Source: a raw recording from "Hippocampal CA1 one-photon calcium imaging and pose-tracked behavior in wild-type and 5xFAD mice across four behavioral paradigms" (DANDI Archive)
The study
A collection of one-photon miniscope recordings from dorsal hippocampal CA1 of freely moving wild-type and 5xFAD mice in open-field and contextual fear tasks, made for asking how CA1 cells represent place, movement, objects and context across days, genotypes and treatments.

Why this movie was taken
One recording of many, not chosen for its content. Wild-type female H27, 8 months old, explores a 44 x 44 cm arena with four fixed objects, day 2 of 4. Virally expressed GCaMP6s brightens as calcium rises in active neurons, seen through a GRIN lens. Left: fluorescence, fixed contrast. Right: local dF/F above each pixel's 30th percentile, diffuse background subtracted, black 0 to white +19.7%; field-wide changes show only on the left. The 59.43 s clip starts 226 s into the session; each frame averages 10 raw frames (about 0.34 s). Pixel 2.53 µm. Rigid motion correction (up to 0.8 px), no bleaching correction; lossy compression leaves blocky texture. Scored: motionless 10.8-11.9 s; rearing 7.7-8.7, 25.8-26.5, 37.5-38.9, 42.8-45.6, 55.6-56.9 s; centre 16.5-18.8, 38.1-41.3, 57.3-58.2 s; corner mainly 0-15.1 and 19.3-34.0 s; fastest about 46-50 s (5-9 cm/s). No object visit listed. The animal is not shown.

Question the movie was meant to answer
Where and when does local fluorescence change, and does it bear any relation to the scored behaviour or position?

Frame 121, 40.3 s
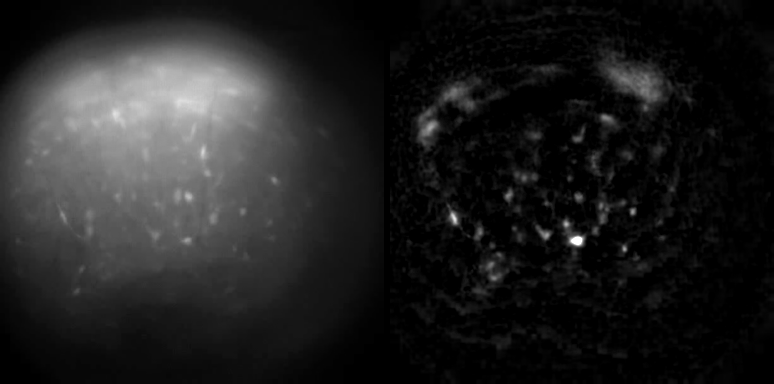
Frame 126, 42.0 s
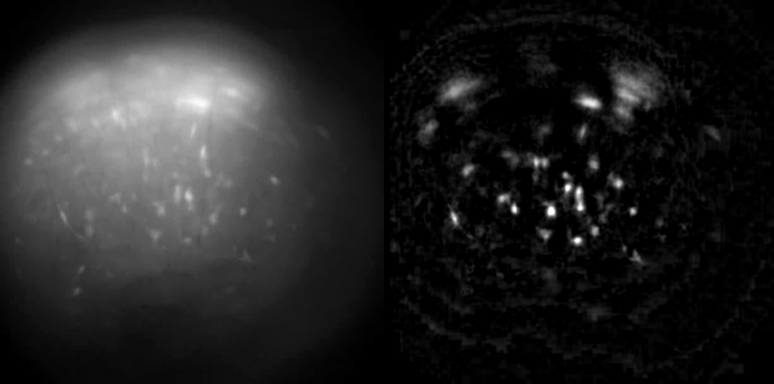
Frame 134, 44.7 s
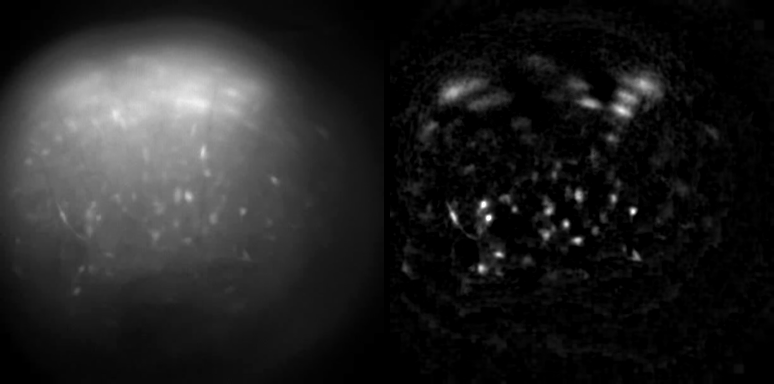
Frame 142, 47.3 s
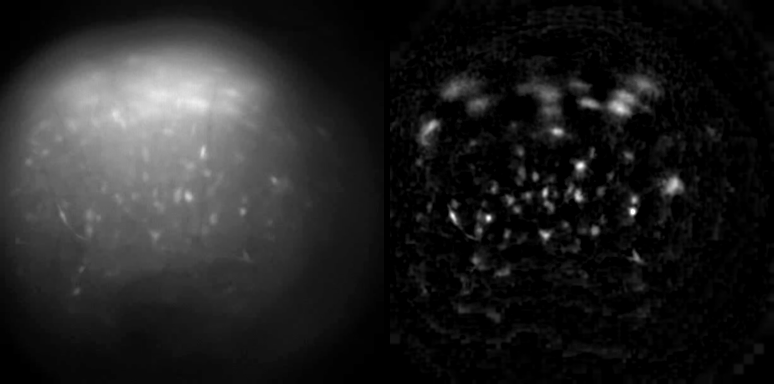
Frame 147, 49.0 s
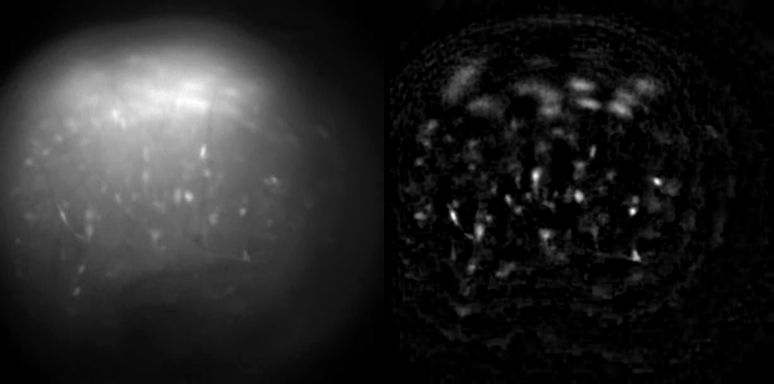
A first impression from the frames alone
A cell that looks silent for 38 s has a very large calcium event, then becomes active again at least twice. Seen: no clear activity at this site in the sheets before about 38.3 s. It then gives the largest compact event of the clip, about 85% in raw fluorescence by the earlier note, with short extensions. The same site appears bright again around 42.0-44.7 s and 53.7-54.1 s. Known: in CA1, a single dendritic plateau potential can give a cell a new place field (behavioural timescale plasticity). Inference: a first giant event followed by renewed firing is the calcium pattern expected of such an induction. An already tuned cell, or one with strong chance bursts, could look the same. It is not clearly relit at the 57.3 s centre entry, which counts against a simple centre field, although 'centre' is a coarse label.

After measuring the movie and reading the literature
Near-silent cell's one huge burst, then weaker activity
In one mouse exploring a familiar arena, one almost silent brain cell gave a weak flicker at 25 s, one very large calcium burst at 38-41 s and weaker bursts later, but the clip cannot show whether the large burst created a new place memory.

First, what is missing. To show that one large event created a place field, one needs the animal's position at each event, its returns to that place, and the cell's earlier activity. None is available for this clip, and the 226 s before it were not seen. Mechanism is therefore untested.

What is seen concerns 1 of 190 sources in one clip. Its raw fluorescence nearly doubles, from 78 to 150, between 38.3 and 39.3 s, then decays with a time constant near 2.2 s. No other source in the clip reaches half that relative size. The rise is in the uncorrected panel, unclipped, with a fixed footprint, so display and motion do not explain it. Averaging over 0.34 s does hide whether it was a plateau or a train of spikes.

The cell was not silent beforehand. At 25.2-25.5 s a small event, about a tenth of the giant one, appears on the same pixel with the same shape (r = 0.88). Later activity is real but less than reported: two clear peaks, a small one at 44.3 s and one a third to a half as large as the giant event at 53.4 s. Brightness at 42-43 s is mainly decay and a neighbour. The signal rises in 1 of 3 centre visits; 2 of 5 rears contain a rise.

How unusual is this? Loosely defined, quiet for 20 s and then the largest event, the pattern occurs in all five other movies, with later events in 22 of 60 sources. At the strength seen here it is uncommon, 1 of 12, and this cell's later increase is at the 95th percentile. Those results count against calling it wholly ordinary. On the other side, the whole field grows more active after 40 s, and other low-activity sources with a large event in this clip were no more likely to fire later (4 of 12) than those without (60 of 125).

The day-3 clip does not decide it. Many cells were matched, but this site gave only a two-frame flicker during a centre visit, within the range of random sites.

The nearest paper opened, PMC12483510, reports large formation events followed by smaller ones, and also larger events that form no field. In an odour task, about 8% of plateau-like events preceded a new field. I favour a sparse or already tuned cell (about 75%), with induction at about 10%. The dataset record does not mention the event, and no data paper was found. It is a candidate for full-session analysis, not a finding about plasticity.

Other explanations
1. Behavioural timescale plasticity inducing a new field (about 10%, lowered from 15% in the first draft; inference). For: large event, near-silence before, weaker events after, the amplitude order of published formation events. Against: an earlier event at the same footprint; rise in only 1 of 3 centre visits; 4 of 12 versus 60 of 125 above; published base rate of about 8% (294 of 3876 plateau-like events around odour cues preceded a field); larger solitary events that form no field.
2. Response to rearing or wall departure rather than place: a version of the best reading, not separable. For: 2 of 5 rears contain a rise and a third follows one. Against: the 53.4 s event precedes the 55.6 s rear by 2 s and that rear has only decay.
3. Non-pyramidal cell or another unidentified source (about 12%): the CAG promoter is not cell-type specific and one-photon imaging cannot identify the cell.
4. Neighbour bleed, motion or display artefact (below 3% for the 38.3 and 53.4 s events): same pixel, r >= 0.9, seen in the uncorrected panel, largest shift 0.8 px. It does explain much of the 42-43 s brightness.

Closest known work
Nearest: PMC12483510 (opened, passages): two-photon CA1 in head-fixed mice; new fields form with a large first transient and smaller later ones, also in familiar environments (311 BTSP-like, 58 non-BTSP-like); larger solitary transients often form no field. Same: amplitude order. Differs: many laps, known position, formation lap gain and backward shift measured.
PMC13247236 (opened, passages): large spontaneous plateau-like events precede odour fields in about 8% of cases. Same: large event, then renewed activity. Differs: repeated trials, odour task.
PMC8775446 (opened, passages): miniscope CA1 in freely exploring mice, about 25% of place fields tuned at the first visit. Same: method and species. Differs: novel circular track; plateau events not addressed in the passages read.
PMC12884766 (abstract only): one-photon CA1 across days; fields form and disappear.
Left as new: nothing about mechanism; only one unproven candidate in a freely moving mouse in an open arena.

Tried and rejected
Processing. Averaging 10 raw frames (0.34 s) cannot create a 93% rise in the unprocessed panel, but it hides burst structure, so a plateau cannot be told from a spike train, and it can dilute brief earlier events, making the cell look more silent. The 59 s excerpt itself can create a 'first' event, since the preceding 226 s were not seen. The per-clip 30th-percentile baseline and the display ceiling affect the right panel, so sizes were taken from the left. One-photon light mixes depths.
First footprint mask covered the whole field; discarded and redone in a check.
First-event order: in this clip the first detected event is the largest in 35 of 147 sources against about 51 by chance. This cell is not one of the 35, because its 25 s event came first, so the count says little about it and is no longer used as support.
Threshold dependence: first-draft counts (23 of 63) became 22 of 60 after removing duplicates, and fall with stricter limits to 13 of 39, 7 of 24 and 1 of 12. The strict count goes against calling the sequence common. H33 supplies 36 of the 60, so movies are unequal.
Day 3: the field was registered (mean-image r 0.88) and 36% of 190 sources matched within 3 px against 10% by shifted chance. At this site a two-frame flicker at 43.3-43.6 s, in that clip's only centre visit, reached 0.06 of the template at r = 0.48; random sites had median 0.04 and 75th percentile 0.07. A day-3 source lies within 1 px. This mildly favours a kept centre response, but bright neighbours overlap and it is not accepted. Absence in 59 s would not refute a field either.

